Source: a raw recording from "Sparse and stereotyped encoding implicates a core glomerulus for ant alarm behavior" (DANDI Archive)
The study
The authors image odour-evoked calcium signals in the antennal lobe, the brain's first smell centre, of living clonal raider ants (Ooceraea biroi). They ask how alarm pheromones are represented across its glomeruli and how alike this is between individuals.

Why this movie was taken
It is one of many recordings in which ants received alarm pheromones, general odorants or paraffin oil (negative control). This worker, 91-98 days into adulthood, received the alarm pheromone 6-methyl-5-hepten-2-one (3%) from 2.3 to 7.3 s. Olfactory sensory neurons express GCaMP6s, which brightens as calcium rises; their axons end in the glomeruli. Two-photon imaging, right lobe; up is lateral, right is anterior, but the picture may be rotated or mirrored. Left panel: fluorescence, dim planes brightened. Right panel: largest rise (dF/F) among planes over the first two volumes, black 0% or less to white +150%; falls are not shown. Movement or depth drift can also cause speckle, patches or bright edges there. Each frame projects 8 of 33 planes (15 µm apart, 35-140 µm deep), so depth is lost and activity between planes may be missed. Sideways movement was corrected, bleaching was not. 40 frames, about 1.2 s apart, 0 to 47.18 s; 0.385 µm per pixel. Nothing is labelled in the frames.

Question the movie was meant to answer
Does fluorescence in the antennal lobe change around this odour stimulus and, if so, where, when and for how long?

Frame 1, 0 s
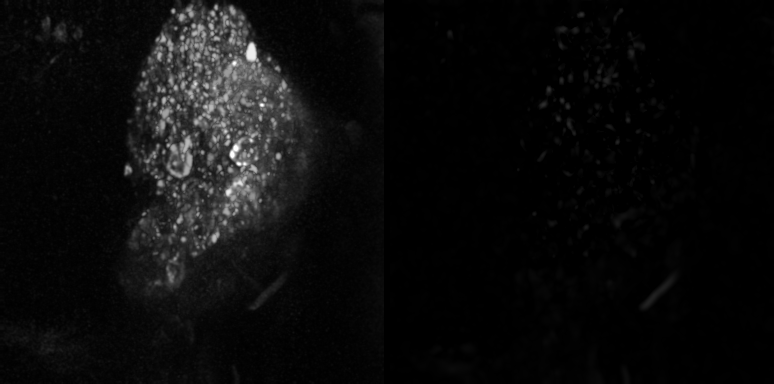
The ant's olfactory sensory neurons are at rest, before the odour arrives. Their cell bodies sit in the antenna and send axons into the antennal lobe. In insects generally, neurons that share a receptor converge on the same glomerulus, where they synapse onto projection neurons and local interneurons; clonal raider ants have roughly 500 such glomeruli. When an odorant opens receptor channels, spikes travel to the terminals and calcium enters there, so GCaMP6s reports the sensory input to the lobe rather than its output.

Resting GCaMP6s already outlines the lobe as densely packed bright grains, probably terminal clusters or small glomerular compartments. A few ring-like profiles suggest axons ending around a glomerulus's rim, as in many insects. Brightness differs between regions, which may reflect axon density, reporter level or resting calcium as well as depth, so it does not by itself mean activity.

The dF/F map holds only faint, scattered specks and one thin streak outside the main lobe, with no coherent glomerulus lit. This volume is part of its own baseline, so near-zero values are expected. The experiment now asks whether 6-methyl-5-hepten-2-one, due at 2.3 s, recruits a few glomeruli or many, and for how long.

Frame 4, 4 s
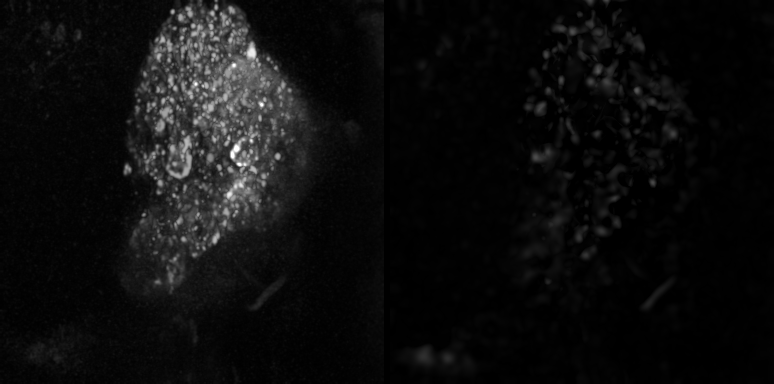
The sensory axons show no clear glomerular response yet, about 1.3 s after the odour was due. Weak dF/F increases, well below the top of the scale, become broader and more numerous across the lobe from about 2.4 s. One small patch near one edge appears then and is still there now; a more compact patch has joined it on the opposite edge by 3.6 s. These could be the first calcium entry into the terminals of a few responsive receptor classes, as odour reaches the antenna and GCaMP6s integrates the spikes.

A slight shift of the brain in depth is at least as likely. Tissue beyond the lobe brightens too, the very bright spot on the lobe's margin shrinks, and the ring-like profiles change slightly, as expected if different slices of axon enter the sampled planes. The densest terminals, a ring-shaped cluster about 11 µm across, have not brightened beyond a few per cent. Real sensory input should instead grow in fixed glomerulus-sized patches during or after the pulse, so the two edge patches and such clusters are the ones to follow.

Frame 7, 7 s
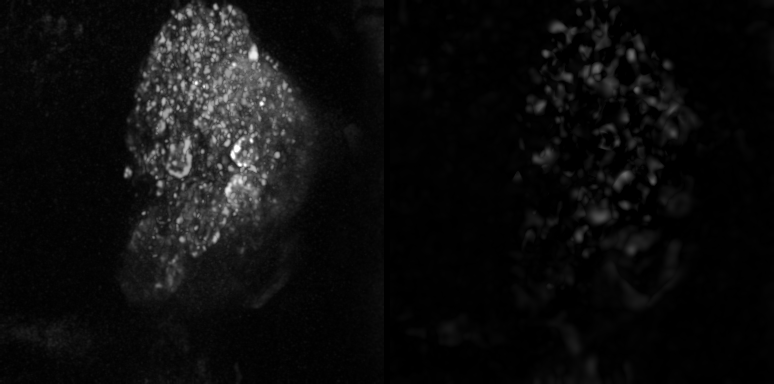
The sensory axons show no strong glomerular response as the odour pulse ends, but one slow change may be starting. The dense terminals take on a rounder outline and their fluorescence is about 10% above its starting level, relative to the rest of the lobe, at 6 and 7 s, after staying within a few per cent until 5 s. This is small enough to be movement, yet it is confined to one ring-shaped cluster of glomerular size.

The compact patch on one edge stays in place and is strongest at about 6 s, but dims by 7 s with odour still due; its partner on the opposite edge barely changes. Steady input should hold or build calcium in the terminals, although receptor adaptation could trim it, so a weak response in the first patch remains possible.

At 7 s new, rounder dF/F patches appear in the lower lobe, but so do broad glows and curved bands beyond its margin, while the thin streak outside the lobe broadens and fades. That combination fits the brain moving in depth, probably more than before, better than odour input. Patches that stay fixed while the brain moves would argue for real input.

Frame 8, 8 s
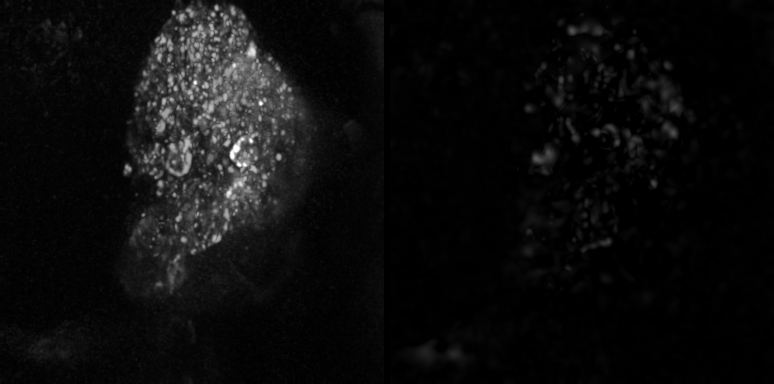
The dense terminals brighten further about a second after odour offset, to about 17% above their start, and a dF/F streak now traces their rim. Sensory axons ending at that glomerulus's rim may be loading calcium late, because odour reaches the antenna after the valve opens or because their spikes build up slowly in GCaMP6s. A new axon slice could look the same, so continued growth in place is the test.

The 7 s patches do not behave like odour-driven input. Most of the rounder patches in the lower lobe and the glows beyond its margin have vanished, whereas GCaMP6s usually fades over a second or more and should leave dimming patches in place. One shaded side of the lower lobe also darkens and the terminal grains look sharper or elongated, so the brain has probably moved in depth again.

The compact patch on one edge stays in place and brightens as its neighbours vanish, and patches on the opposite edge persist too. Terminals there may hold calcium that outlasts the pulse. However, the compact patch borders a ring-like profile that also changes shape, and new glow appears well outside the lobe, so movement could explain it.

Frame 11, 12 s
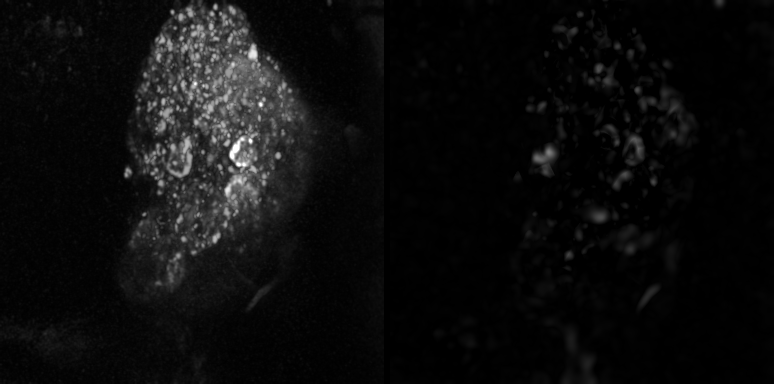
One glomerulus now shows a delayed rise that is probably real sensory input. The dense terminals climb steadily from about 17% above their start at 8 s to about 30% by 11 to 12 s, while the lobe as a whole dims slightly, and their dF/F forms a ring, clear from 10 s. Calcium in axons ending around the rim would produce this. The same ring-shaped cluster rises in a second recording of this ant with the same odorant, and a cluster in the same region rises in three other ants given it, but the cluster stays nearly flat when this ant receives isopropanol. Only a few of the lobe's roughly 500 glomeruli respond to the alarm pheromones tested in a related study (PMC11265976), so a single glomerulus would not be surprising. A slow change of axon slice remains possible.

The compact edge patch also holds its place and brightens slightly from 8 to 11 s, which lingering odour or a lasting shift in depth could explain equally well.

Movement best explains the streak outside the lobe returning at 10 s, the glows beyond the margin, the arched profile appearing beside the dense terminals by 12 s, and the rounded lower-lobe patches that reappear at 11 s but rearrange by 12 s.

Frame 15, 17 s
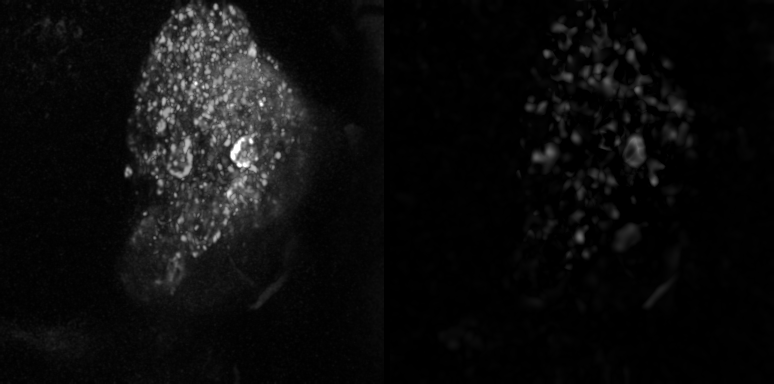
The dense terminals keep loading calcium, or appear to, about 10 s after offset: their fluorescence climbs smoothly from about 33% above its start at 13 s to about 42% by 17 s, and the dF/F ring fills out. Their climb ignores the shifts going on around them, which favours a slow, lasting response in one glomerulus, perhaps driven by odour clinging near the antenna or by persistent firing.

The brain meanwhile seems to shift back and forth in depth. At 12 and 16 s a compact patch in the lower lobe and a glow well beyond the lobe appear together. At 13, 15 and 17 s both are gone and a rounder patch beside the first is clearer. Terminals loaded with calcium would not be expected to switch off and return in step with tissue outside the lobe. Muscle contractions or haemolymph pumping probably move the brain, though volumes over a second apart cannot reveal the rhythm.

The compact edge patch outlasts these switches and stays fairly steady until 16 s, then dims at 17 s, so lingering input there remains possible. More grains brighten across the upper lobe, where slow drift is likelier than late, widespread calcium entry.

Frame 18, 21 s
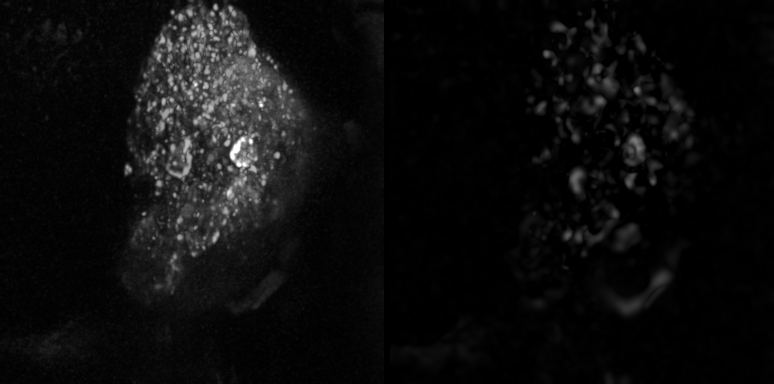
The dense terminals reach a plateau some 14 s after offset, about 43% above their start from 17 to 21 s, so the glomerulus that has loaded since the end of the pulse now probably holds its calcium. Their dF/F ring gains an inner spot, which may be a different axon slice within a glomerulus that stays bright.

The other candidate weakens. The compact edge patch dims at 18 s, nearly vanishes by 19 s and leaves only faint fragments at 21 s. GCaMP6s could lose much of its signal in that time, but this loss comes just as a broad curved dF/F band appears beyond the lower lobe, where the thin streak widens. One depth shift would explain both better than terminals finally falling silent; it barely touches the dense terminals.

On the other side of the nearby ring-like profile, a new compact patch appears at 18 s and stays to 21 s. New input to one glomerulus is possible, but axons entering the sampled plane are likelier. A curved profile forming in the lower lobe also suggests a new depth. The rounded lower-lobe patch persists throughout, so slow calcium change there cannot be excluded.

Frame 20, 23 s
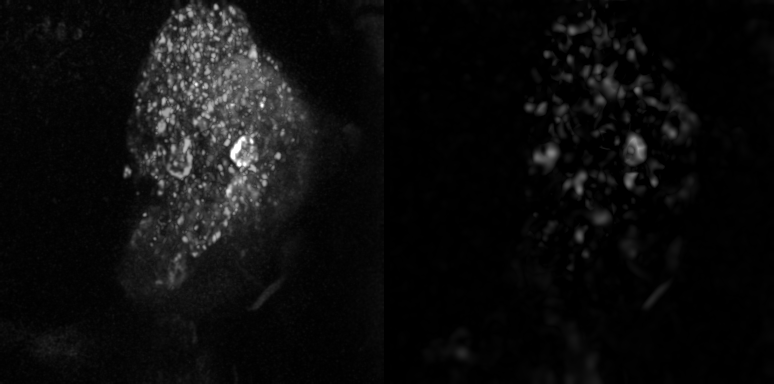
The dense terminals brighten a little more, to about 50% above their start at 23 s, while the brain seems to move back towards its depth before 19 s. The inner spot fills more of the dF/F ring. Because the cluster held its level through both the shift at 19 s and this reversal, lasting calcium in that glomerulus is likelier than an axon slice that happens to be bright, although part of the latest step may come with the movement.

The compact edge patch behaves differently. It returns at 22 s and is stronger at 23 s, just as the broad curved band beyond the lower lobe collapses to the thin streak. No second pulse was given, so terminals there had no known reason to fall silent and refill in step with tissue outside the lobe. A spontaneous burst in those neurons could brighten the patch, but would not explain the band.

The curved profile in the lower lobe also disappears within one volume. The rounded lower-lobe patch goes with it, and a patch at 23 s sits elsewhere, so the slow calcium change I left open there now looks unlikely.

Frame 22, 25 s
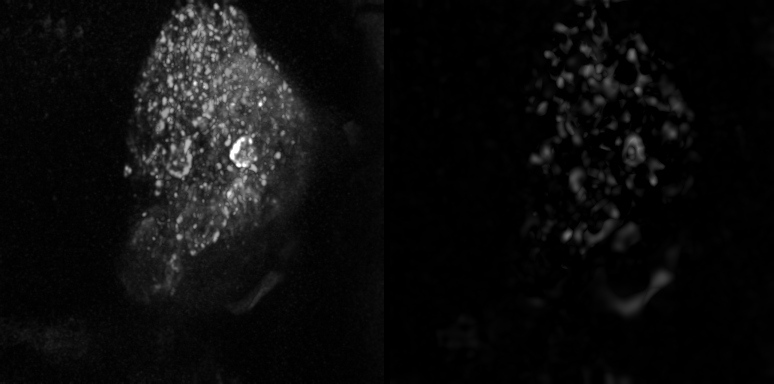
The dense terminals stay about 50% above their start, some 17 s after offset, while the brain probably returns to a depth close to that of 19-21 s. Their dF/F ring dims slightly by 25 s and the inner spot stands apart again, a change of a few per cent in fluorescence laid over the much larger lasting rise. Movement can explain the small dip, and sustained calcium in the glomerulus the rise beneath it.

The compact edge patch is still strong at 24 s but loses about half its dF/F by 25 s, just as the broad curved band reappears beyond the lower lobe and curved profiles return inside it. This is the second time patch and band have traded places, which strengthens the case that movement, not terminals switching on and off, controls the patch's rapid changes.

At 24 s the streak outside the lobe disappears while the patch stays bright, so the brain probably passes through several depths rather than only two.

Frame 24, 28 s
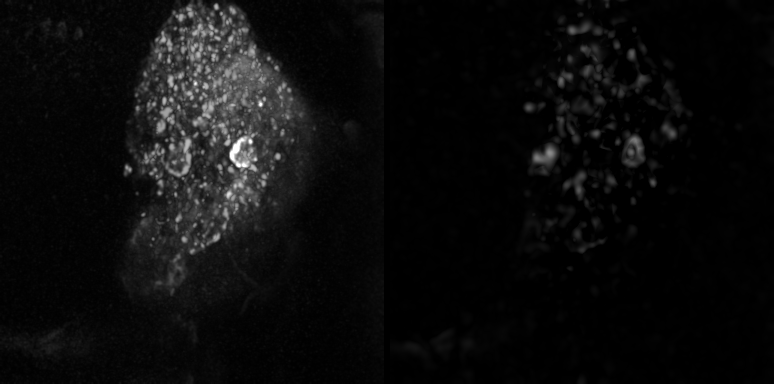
The dense terminals hold their signal, still nearly 50% above their start some 20 s after offset, with ring and inner spot unchanged while the brain slides back towards the depth it held at 24 s. Their steadiness through a shift that reshapes the tissue around them supports sustained calcium in that glomerulus rather than a bright slice passing through the sampled planes.

The compact edge patch, by contrast, follows the shift. It recovers in steps, from about half strength at 25 s to a bright two-part patch at 28 s. Over the same volumes the curved band beyond the lower lobe narrows to a thin V and then vanishes. At 27 s both are present at intermediate strength, as a graded depth shift predicts. A slow, spontaneous calcium rise could brighten the patch, but would not remove a structure outside the lobe, and fine curved strands now appear near where the streak had been.

The curved profiles inside the lower lobe fade by 27 s, and a thin arched rim is seen there at 28 s, again suggesting a different slice of axons.

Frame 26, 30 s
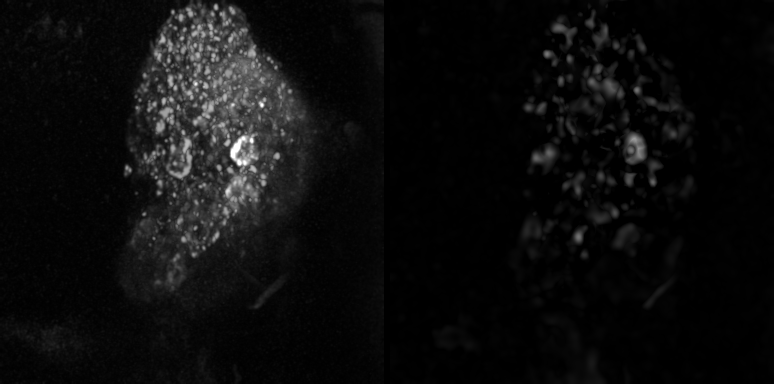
The dense terminals reach their strongest signal, about 55% above their start, some 23 s after offset, and their dF/F ring becomes fuller around its inner spot. The slow rise in this glomerulus has therefore not begun to decay, far longer than GCaMP6s alone would hold it; its sensory axons may still be firing or clearing calcium slowly, though the last small step may be movement.

The brain is probably moving through depth again. The streak outside the lobe returns at 29 s and lengthens by 30 s, while the compact edge patch dims in place. A glow well beyond the lower lobe flares at 29 s and fades by 30 s, when a fainter one appears elsewhere; structures outside the lobe have no reason to follow receptor input.

By 30 s broader, rounded dF/F patches appear in the lower and upper lobe, and a hazy cluster of terminals brightens just below the dense terminals. They have glomerulus-like sizes, so spontaneous firing in a few receptor classes is possible, but their arrival together in one volume, with the outside changes, favours newly exposed axon slices.

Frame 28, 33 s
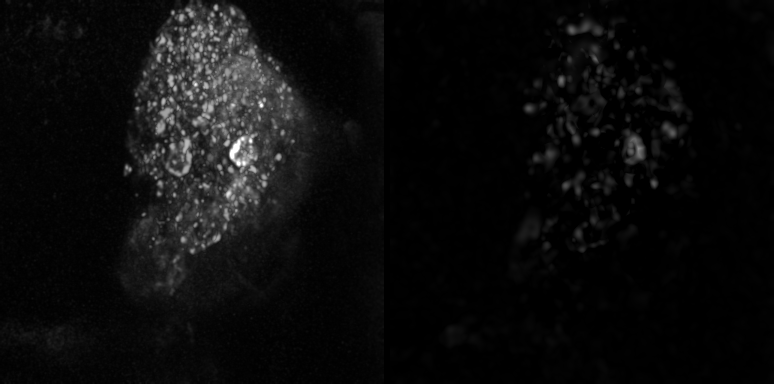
The dense terminals remain about 50% above their start, about 25 s after offset. Their dF/F ring dims slightly from 30 s and its inner spot fragments, so the extra fullness at 30 s was probably movement, but most of the lasting rise stays in place, as sustained calcium in that glomerulus would.

The brain has probably moved to another depth between 31 and 33 s. The rounded patch in the lower lobe fades by 31 s. The upper-lobe patches persist in altered shapes, then mostly break into small specks by 33 s. Terminals recovering from a spontaneous burst could dim this quickly, but the streak and the glow beyond the lobe are lost in the same step, and the hazy cluster below the dense terminals resolves into sharper grains. Thin curved outlines replace the rounded lower-lobe patches, as a new slice of axons would.

The compact edge patch keeps dimming in place, while a patch near the opposite edge strengthens by 31 s and stays. At 24 and 28 s the patch was bright when the streak was absent; now the streak is absent and the patch is weak, so depth switching alone may not set its level. Slow drift or fading calcium could lower it.

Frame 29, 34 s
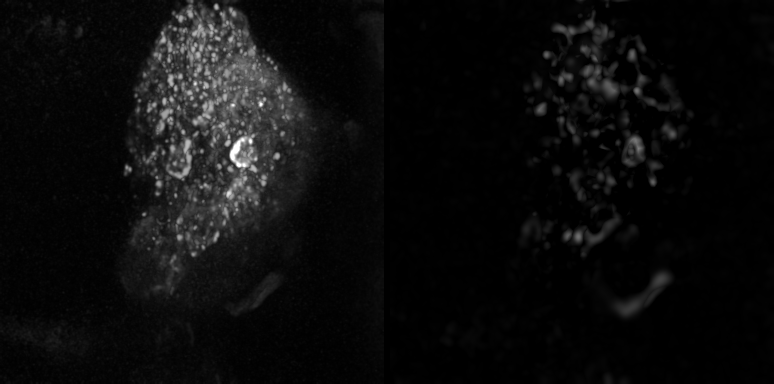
The dense terminals keep their rise, still about 50% above their start almost 27 s after offset, with dF/F ring and inner spot slightly dimmer. They lose almost nothing in the same step that nearly abolishes the compact edge patch, so the two signals probably have different causes.

The brain has probably returned close to the depth it held at 19-21 s and 25 s. The broad curved band beyond the lower lobe reappears within one volume, and the streak there returns as a wide strip in the fluorescence itself. In the same step the compact edge patch, already dimming, falls to faint traces, and a curved profile forms again in the lower lobe. This is the third time patch and band have traded places, so the patch's rapid changes are best read as an axon slice moving in and out of the sampled planes.

A rounded patch brightens in the upper lobe. Spontaneous firing in one receptor class could do this, but thin branching strands appear nearby in the same volume, favouring newly exposed axons. The patch near the opposite edge persists.

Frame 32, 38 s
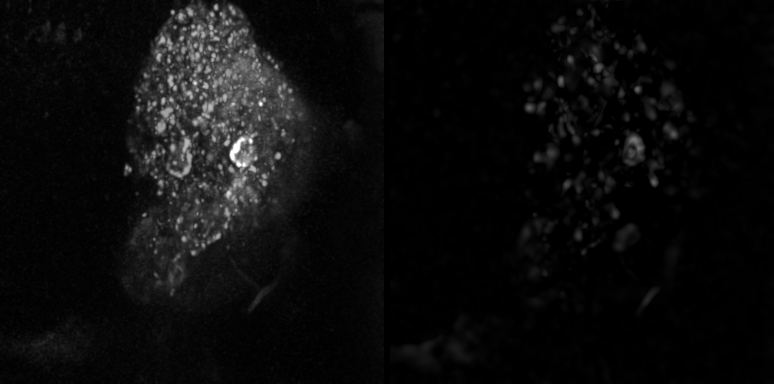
The dense terminals hold close to 50% above their start about 30 s after offset, as the brain probably slides out of the depth it reached at 34 s. Their signal has outlasted several depth changes, so lasting calcium in that glomerulus remains the better reading, although a fixed offset in depth relative to baseline cannot be ruled out from this recording alone.

The curved band beyond the lower lobe stays broad at 35 s, weakens by 36 s and shrinks to a thin streak by 38 s. Over the same volumes the compact edge patch regrows from traces to a modest two-part patch. Their reciprocal change again argues against terminals refilling with calcium. Fine strands sharpen beside the streak in the fluorescence, and a glow builds well beyond the lobe.

The rounded upper-lobe patch dims at 35 s, recovers at 36 s and is largely lost by 38 s. Repeated firing in one receptor class could do this, but the curved lower-lobe profile also breaks up by 36 s, so changing axon slices remain likelier. The patch near the opposite edge barely changes.

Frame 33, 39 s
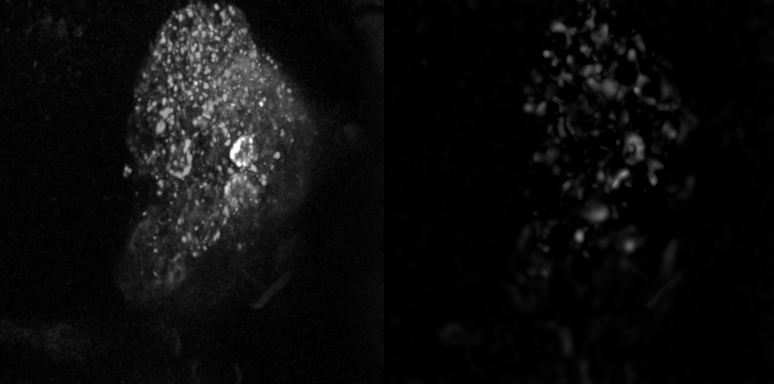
The dense terminals stay about 50% above their start almost 32 s after offset, with a clearer inner spot in their dF/F ring, while the brain has probably shifted abruptly in depth within one volume. The glomerulus's rise again survives a change that rearranges its neighbours, as lasting calcium would.

Below the dense terminals, a cluster gains an arched rim in the fluorescence, matched by a short curved dF/F streak, while rounded patches appear in the upper and lower lobe. This recalls the combinations at 7 and 12 s, so the brain may be passing through a similar depth. Spontaneous firing in several receptor classes could light glomerulus-sized patches, but would not also remove the glow well beyond the lobe, add strands elsewhere outside it and turn the streak there into a fainter, broader outline.

The compact edge patch dims again, so its regrowth by 38 s was not sustained. The patch near the opposite edge changes little, and whether it holds any calcium is untested.

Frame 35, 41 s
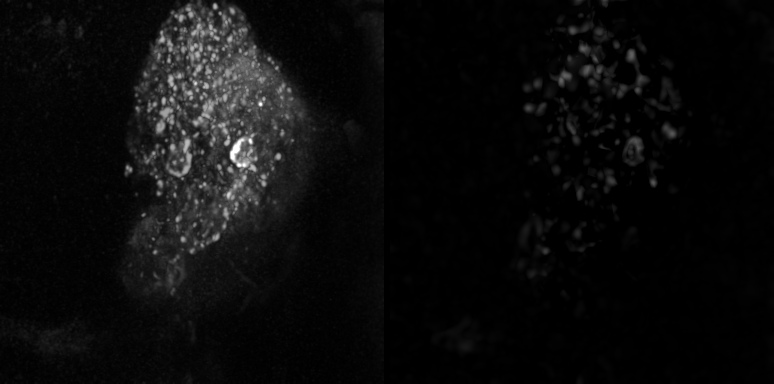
The dense terminals start to decline slightly, to about 45% above their start some 34 s after offset, and their dF/F ring dims but persists. Calcium in that glomerulus may at last be falling slowly, though the same step lowers dF/F across most of the lobe, so movement towards the baseline depth probably contributes.

The brain has probably moved through two more depths. The larger rounded lower-lobe patch and the curved streak below the dense terminals disappear by 40 s, as a broad curved band and a glow flare beyond the lobe. By 41 s the band is gone and the glow has dimmed; in the fluorescence, fine strands replace the streak, much as at 28 s. Terminals ending a spontaneous burst could lose the rounded patches this fast, but would not rearrange structures outside the lobe. Upper-lobe patches survive at 40 s and weaken by 41 s.

The patch near the opposite edge persists. The compact edge patch shows no clear recovery even without the band, so their trade-off is not strict; besides moving with the brain, it has faded slowly since 28 s.

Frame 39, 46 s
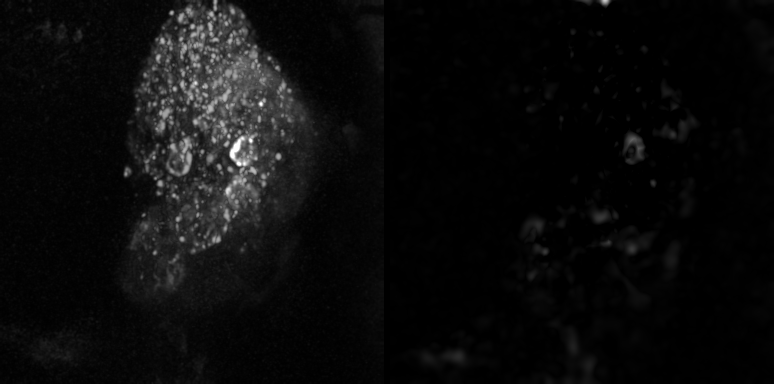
The dense terminals still shine over 40% above their start at 46 s, about 39 s after offset, when most of the lobe around them has returned close to baseline. Their dF/F ring even brightens slightly as nearly all the upper-lobe dF/F disappears, which is strong evidence within this recording that their rise is not the general movement pattern. Lasting calcium in one glomerulus fits best, though a tilted or uneven shift could spare it.

The brain has probably made another abrupt shift between 45 and 46 s. At 44 s a rounded patch in the upper lobe and a compact one in the lower lobe appear together with the broad streak outside the lobe. By 46 s the streak is gone, and the upper-lobe dF/F, which had dimmed only slightly at 45 s, goes with it. Terminals across many receptor classes would not be expected to clear calcium together within one volume, so the grains that brightened from 17 s were probably displaced axon slices rather than late, widespread calcium entry.

The return towards baseline is only partial: lower-lobe patches and outside glows remain, and a bright spot appears at the lobe's top edge. The compact edge patch is now absent.

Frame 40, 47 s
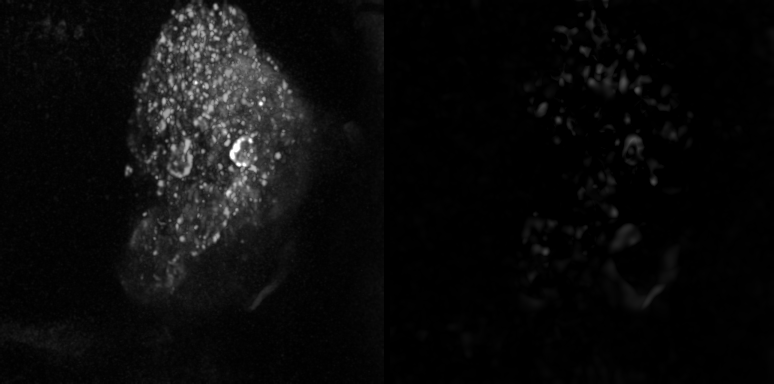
The dense terminals end the recording about 40% above their start, 40 s after offset, with a dF/F ring dimmer than at 46 s. One glomerulus has therefore probably carried a slow sensory response: it began to rise around the end of the pulse, climbed for some 20 s and declined only a little, while the brain moved around it. A slow change of axon slice is less likely, since the same cluster also rises in this ant's second recording with this odorant but not with isopropanol.

The brain has probably shifted in depth once more. Small dF/F grains return across the upper lobe within one volume, just as the streak and a V-shaped band reappear beyond the lower lobe and the bright spot at the lobe's top edge and the far glows vanish. Spontaneous firing across many receptor classes could light the grains, but would not swap structures outside the lobe. In the lower lobe, patches break into grains while a new rounded one appears, as a different axon slice would.

No other glomerulus rose and stayed fixed in this way. Movement could mask weak or brief responses, and further responsive glomeruli may lie in unshown planes.

